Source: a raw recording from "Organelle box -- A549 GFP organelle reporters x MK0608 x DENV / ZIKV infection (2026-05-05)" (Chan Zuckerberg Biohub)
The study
Live A549 human lung adenocarcinoma cells carrying one GFP organelle marker and one mCherry virus reporter are imaged in 3D every 6 h on a spinning-disk confocal, with MK-0608 (an inhibitor of viral genome replication) or DMSO, and with dengue virus, Zika virus or no infection.

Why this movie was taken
It is one of 16 fields of an uninfected well given 30 µM MK-0608; an uninfected DMSO well (D2) was filmed with the same marker. Nobody chose it for what it shows. Top left: GFP-G3BP1, a stress granule marker (maximum projection, which may not span the cells' whole depth). Top right: label-free phase, one plane. Bottom left: mCherry pAL40, a dengue infection sensor; from general knowledge, such sensors sit in the endoplasmic reticulum and enter the nucleus once cut by viral protease. Bottom right: merge, GFP green, mCherry magenta. Four frames, at 0, 6, 12 and 18 h after the first; the time of drug addition is not given. 0.353 µm per pixel. Fluorescence is reduced in size, at gamma 0.7 and fixed contrast; bright parts can saturate. Bleaching, drift and focus are uncorrected, and cells can move, divide or detach unseen between frames.

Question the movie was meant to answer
Without virus but with the drug, how do the cells, G3BP1 and the sensor look, and does anything change over 18 h?

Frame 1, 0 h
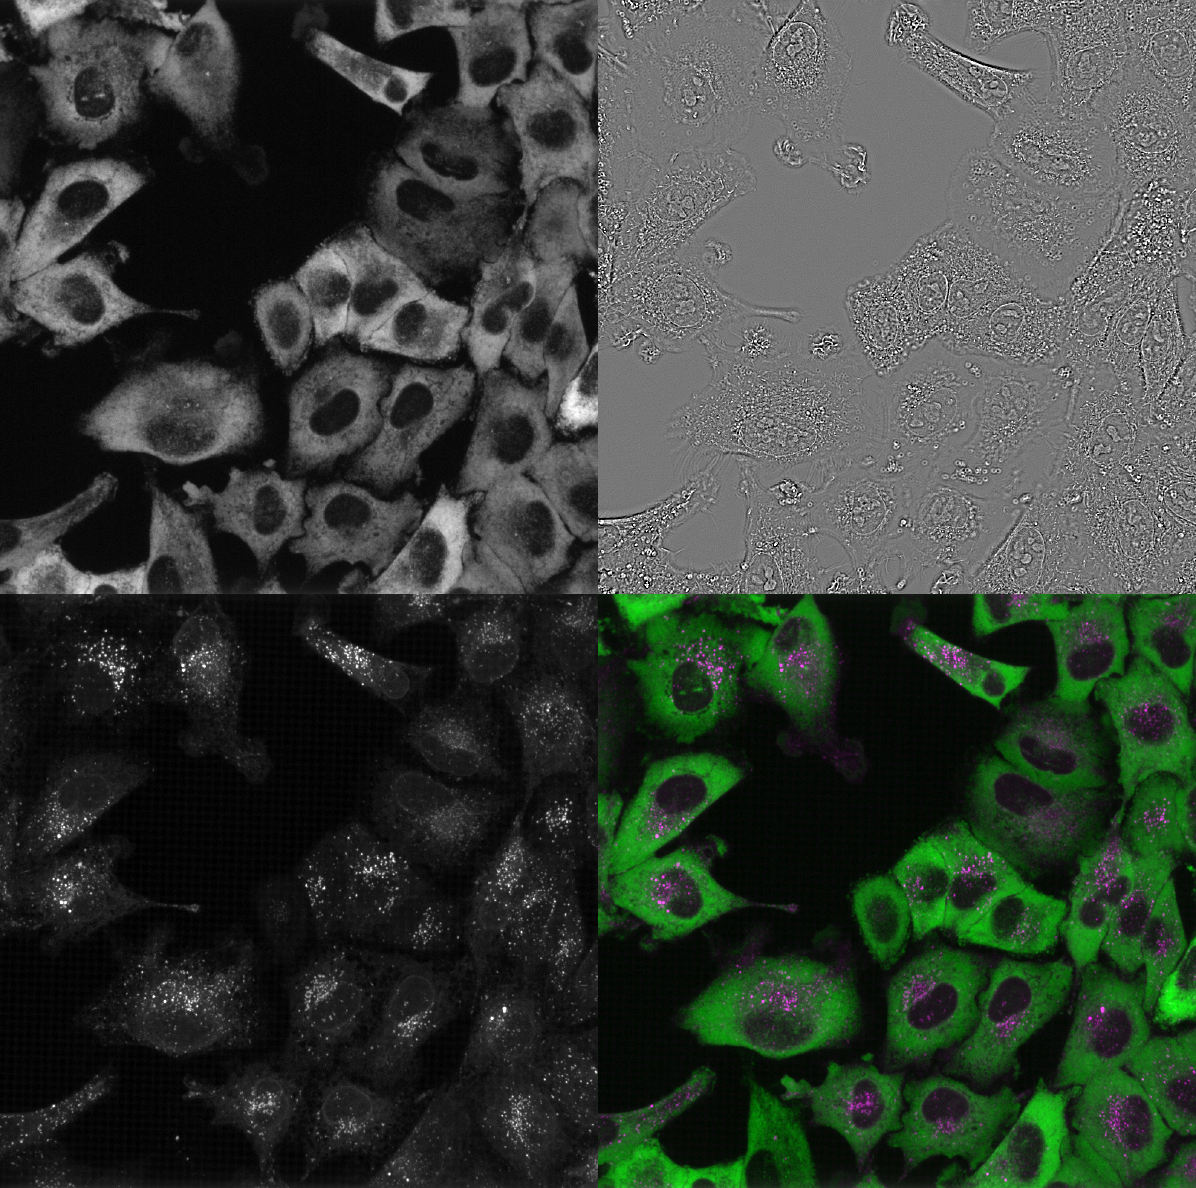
These A549 cells, a lung carcinoma line, keep G3BP1 dispersed in the cytosol, the expected state while translation proceeds without strong stress. When initiation stalls and untranslated mRNA accumulates, G3BP1 binds that RNA and condenses into stress granules. Here it fills the cytoplasm almost evenly and is largely excluded from nuclei, with no cell carrying a field of granules. A handful of cells hold one sharp bright speck, and the large spread cell holds several fainter ones; these overlap sensor puncta hardly more than chance would give, so they could be small G3BP1 assemblies or bright material of another kind. Brightness differs between neighbours, probably reflecting unequal expression and cell thickness.

The dengue sensor should stay outside the nucleus unless viral protease cuts it. Most nuclei are indeed dark, some with a faint rim that fits nuclear envelope, continuous with the ER. Its strongest signal, however, is perinuclear puncta, possibly lysosomes, where mCherry resists degradation (PMC10085801); no lysosome marker tests this. One oval cell at the edge of the central cluster has G3BP1 but almost no sensor, so not every cell could report.

MK-0608, a nucleoside analogue aimed at viral RNA polymerase, has no viral target here, so the film probes host tolerance and sensor background. Cells are mostly spread and attached in a patchy layer covering about two thirds of the field, some with tails; phase shows granular cytoplasm and clustered blebs or debris in the gaps.

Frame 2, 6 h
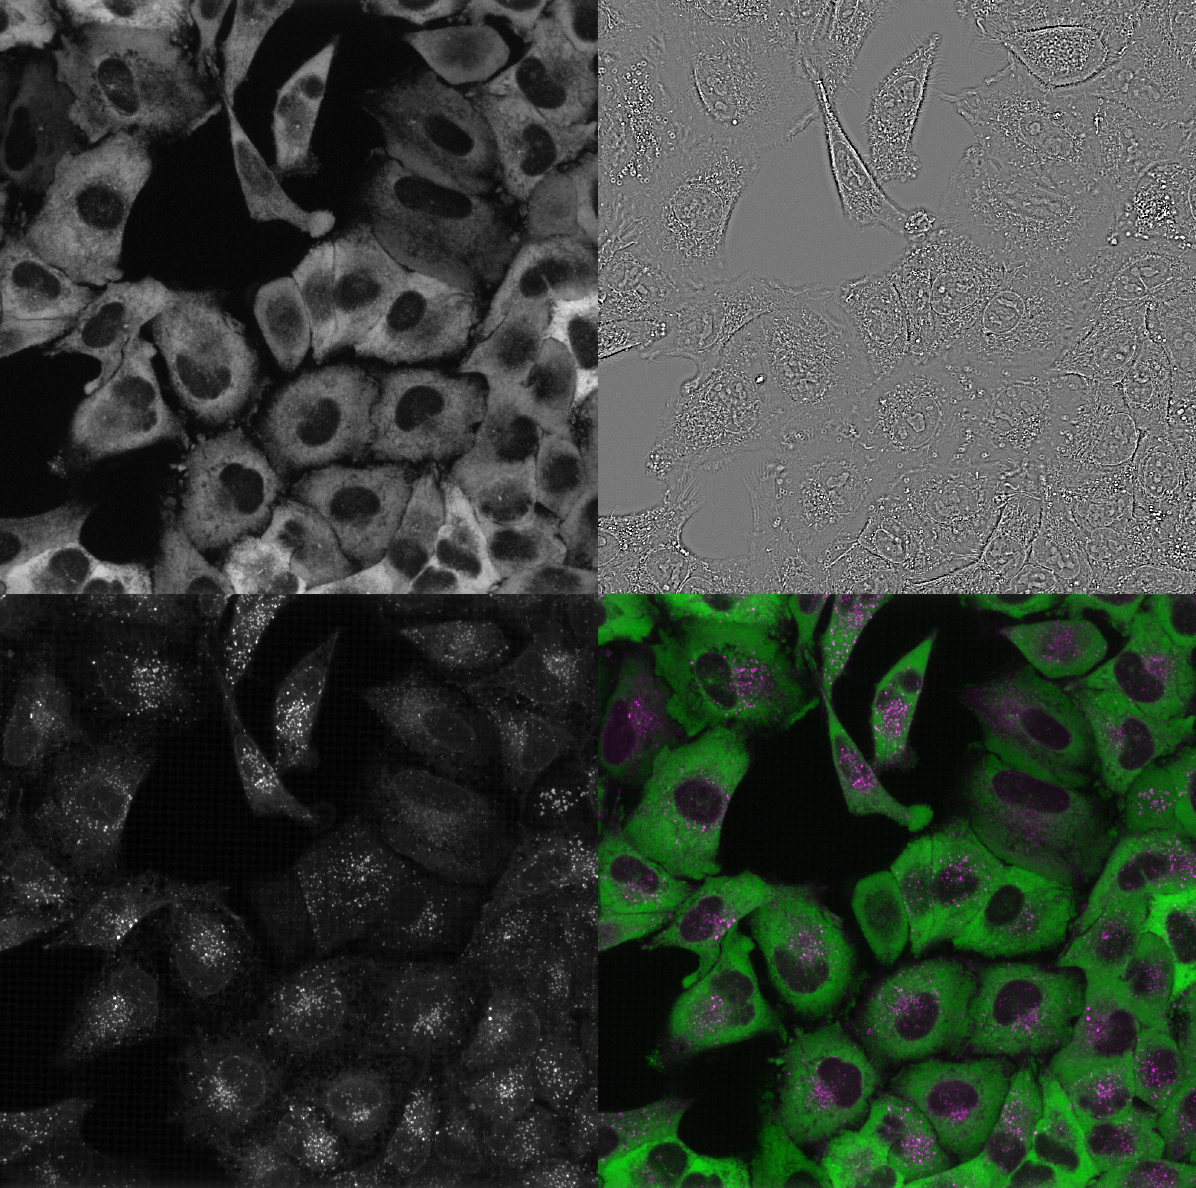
The cells keep migrating and spreading, so the layer grows from about 65% to 77% of the field while G3BP1 stays dispersed. Cells now occupy much of the lower-left gap. Two slender cells lie in the gap near the top, and either could be the single one seen there before, so its path cannot be followed. Movement alone could explain this filling; no division is captured. One cell on the far side of the upper gap has drawn up into a thick body, which hides its nuclear outline: it could be contracting as it moves or starting to round for mitosis. The narrower slender cell ends in blebs that contain G3BP1, so some of the blebs noted earlier are probably live cell ends rather than debris.

G3BP1 still shows no convincing granules, giving no sign at this sampling of a sustained block in translation; brief granules could be missed. Nuclei stay largely free of sensor, as expected without viral protease, and the oval cell still lacks it. In the pair below the cluster, nuclei have changed from oval to indented, with puncta gathered nearby; other nuclei were already indented at the start. Organelles crowded around the centrosome may press there, though cell spreading or nuclear rotation could contribute.

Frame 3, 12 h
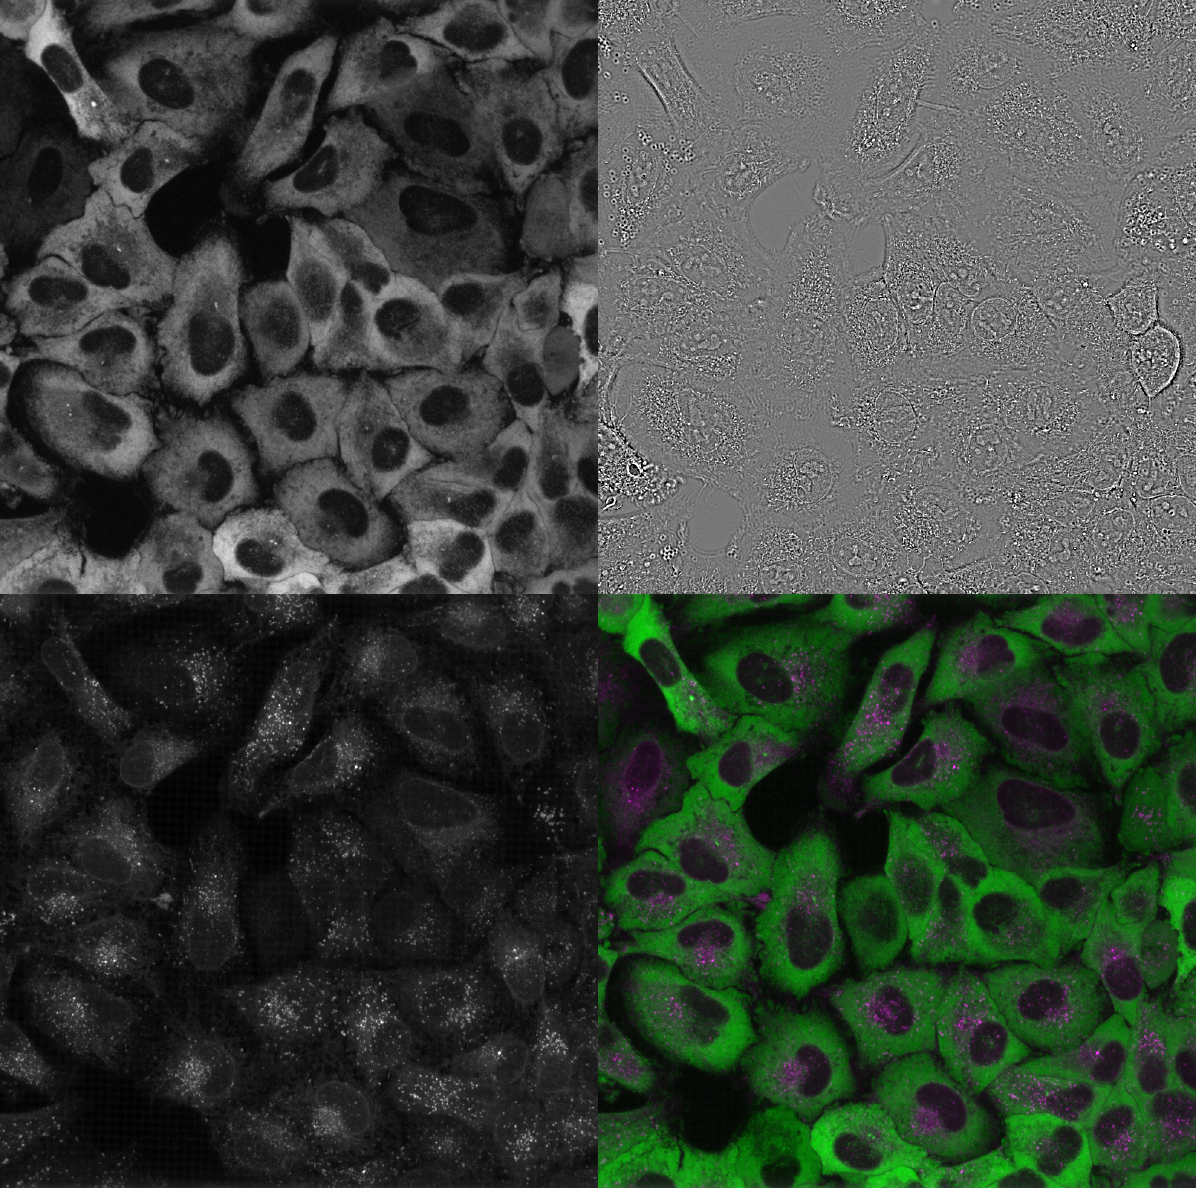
The cells close most of the central gap by moving in and flattening, so the layer now covers about 86% of the field. One elongated cell lies where bare substrate was, and a slender cell near the top has broadened, its tail reaching the remaining hole. Motility and adhesion therefore persist with the drug present.

The cell cycle also runs. At the field's far edge, beside the central cluster, a small cell has drawn up with a sharp phase border; G3BP1 spreads through its former nuclear space except for a dark bar across the middle, which fits condensed chromosomes after envelope breakdown. The central cluster has gained a nuclear profile, five where there were four. The new pair of nuclei lie back to back, each with its own group of sensor puncta on the outer side, so a recent division is the likeliest reading, though a lobed nucleus or an arriving cell is not excluded.

G3BP1 stays mostly dispersed. A few cells hold one or a few bright specks, but they are no more numerous than in the first frame, so they are not a growing stress response.

Sensor puncta are dimmer, continuing a decline under way since the first interval, perhaps from flattening, turnover or bleaching, and nuclear rims stand out more; nuclei have not clearly filled. Among the lower cells, several puncta clusters still sit beside nuclear indentations, which fits organelle crowding without proving it.

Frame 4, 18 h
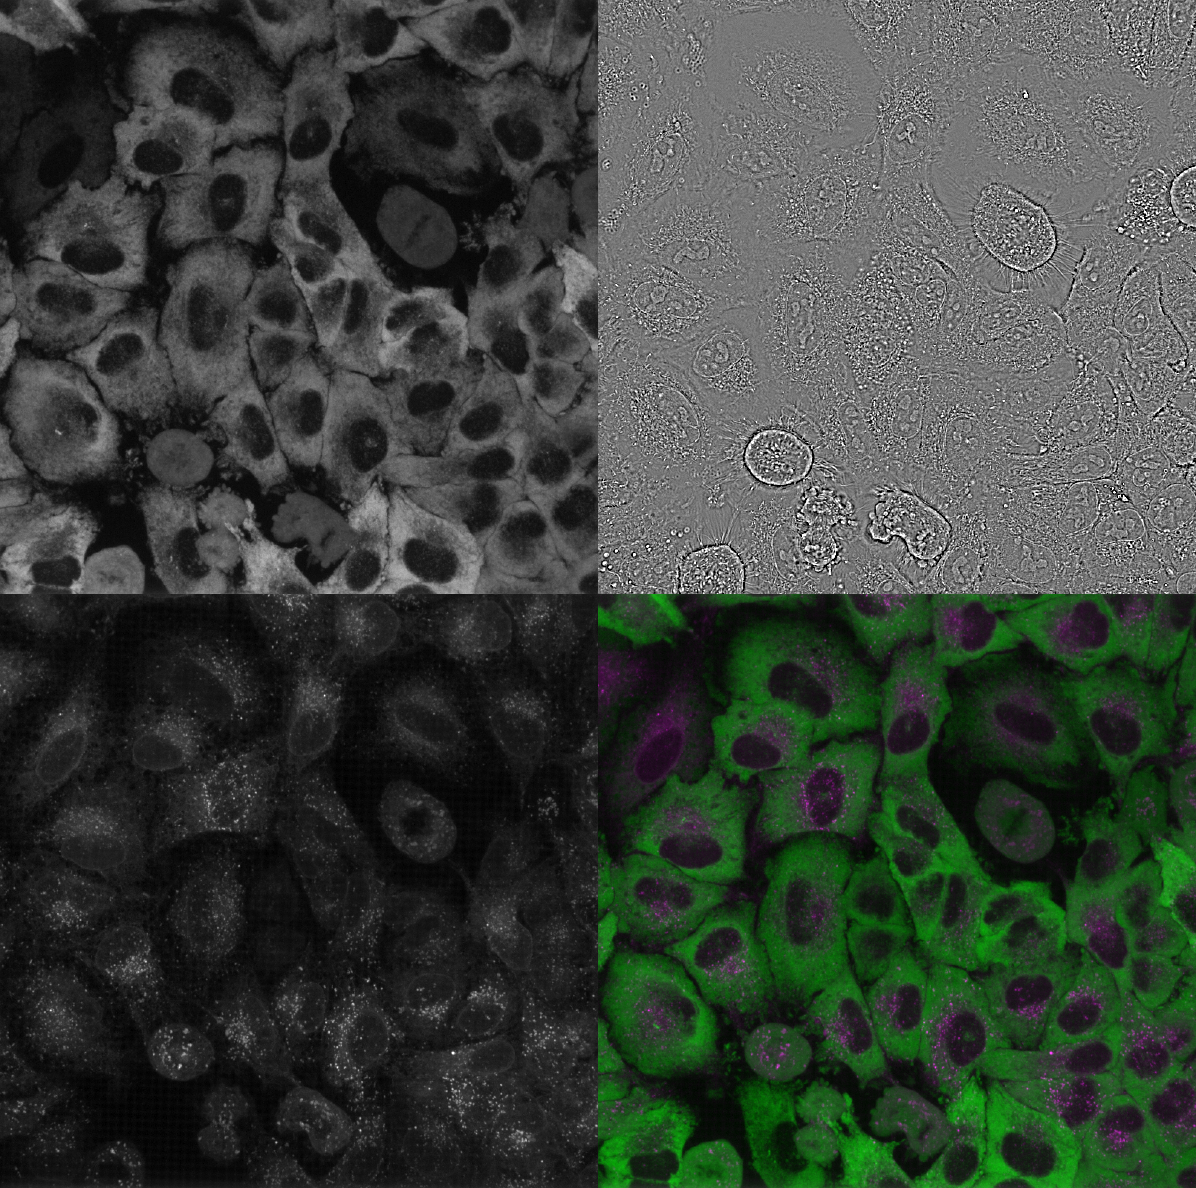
Many cells are now dividing or newly divided, so the cell cycle continues with MK-0608 present. The large, G3BP1-dim cell beside the central cluster has probably rounded up, leaving retraction fibres; a bar that excludes G3BP1 crosses it, fitting a metaphase plate. G3BP1 floods the former nuclear space because the envelope has broken down, while the sensor keeps a dark centre, as expected if ER is kept out of the spindle (PMC9066052). Three more round cells look mitotic, two of them cut by the field edge; the one at the lower edge also has a sensor-free centre.

The central cluster, oval cell included, now shows eight nuclei, mostly in matched pairs, where there were five; the sensor-negative oval cell has apparently become two smaller sensor-negative cells. The drawn-up cell at the far edge has also given way to two small neighbouring cells, probably its daughters.

Near the lower gap, a lobed cell holds two G3BP1-poor patches about 13 µm apart, both also low in sensor, which fits separating chromosome sets in anaphase or telophase. The blebbing pair has two nearly equal bodies, each with a faint G3BP1-poor patch, and is probably in cytokinesis, when cortical contraction often causes blebs; apoptosis is less likely but not excluded.

This many rounded cells may be chance, partial synchrony or mitotic delay. Elsewhere neighbours have filled the central hole. G3BP1 remains dispersed apart from isolated specks, and interphase nuclei still show no clear sensor filling, giving no sign of sustained stress or sensor cleavage.

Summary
A549 cells spread, crawl and divide on the substrate, while two reporters watch translation stress (G3BP1) and dengue protease (the ER sensor). At 0 h the layer was patchy, G3BP1 was dispersed in the cytosol, and the sensor sat mostly in perinuclear puncta outside dark nuclei. By 6 h cells had moved into the lower-left gap, and by 12 h flattening and migration had nearly closed the central one; cover rose from about 65% to 86%. Isolated G3BP1 specks were present in every frame without increasing, and the cytosolic pool never visibly emptied into stress granules. Sensor puncta dimmed steadily from the first interval, leaving nuclear rims easier to see.

At 12 h one cell at the field's edge already looked mitotic and the central cluster had gained a nucleus. At 18 h the G3BP1-dim cell beside the cluster had rounded up with a probable metaphase plate. Its G3BP1 mixed through the former nuclear space, while the sensor stayed out of the centre, as expected for ER around a spindle. Three other cells had rounded, two more looked to be separating, and the cluster had gone from four nuclei at 0 h to eight, with the sensor-negative cell apparently becoming two. Proliferation and motility therefore continued with the drug present.

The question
Largely answered for this field. All four frames show attached, motile cells with dispersed G3BP1 and no clear sensor filling of interphase nuclei. Thus 30 µM MK-0608 shows no sign of sustained stress-granule assembly or false sensor activation here, which agrees with low toxicity in Vero cells, where the 50% cytotoxic concentration was above 357 µM (PMC4862633). What changes is crowding (0 to 12 h), fainter sensor puncta, slightly fainter G3BP1, and mitosis (12 and 18 h). Three DMSO fields also crowd, keep G3BP1 dispersed with similar specks, and show no clear nuclear filling. Puncta contrast fell by about half here and by about 20 to 50% in DMSO, and G3BP1 by about 20% here and 10 to 25% there, so neither fading needs the drug; bleaching, flattening or turnover could cause it. Two other drug fields filled as completely as the DMSO ones. This is one well per condition and fields may overlap, so small effects on growth or death could be missed. Brief granules could fall between frames. Neither reporter's ability to respond is tested here, because there is no stressor or virus.

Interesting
1. Mitotic cells cluster at 18 h: four rounded and two apparently separating. The three DMSO fields then hold none or one rounded cell each, and two other drug fields one or two, one of these with further blebbing bodies. Rounded cells appear earlier in both wells, so chance or partial synchrony could explain this, but mitotic delay is not excluded. I am fairly sure of the metaphase cell and the lobed dividing cell, less so of the blebbing pair. Imaging every 5 to 10 min with DNA and caspase dyes, in drug and DMSO, would time mitosis and separate these fates.

2. The sensor-negative cell keeps G3BP1 and apparently passes its lack of sensor to both daughters. The construct may be lost or silenced, leaving a lineage blind to infection. The division is likely but was not seen directly. Sorting negative cells, measuring sensor DNA and RNA, and infecting them with viral antigen staining would test this.

3. Sensor puncta gather beside nuclear indentations in some cells, most strikingly in a few of the lower ones. Lysosomes crowded around the centrosome may press on the nucleus. The link is weak overall: across three drug fields and three DMSO fields, only about six in ten clearly indented nuclei had more puncta on the indented side, with no difference between wells. Indented nuclei are also present from 0 h and without drug. LAMP1 and centrosome markers would identify the structures, and dispersing lysosomes or depolymerising microtubules would test whether the indentations relax.

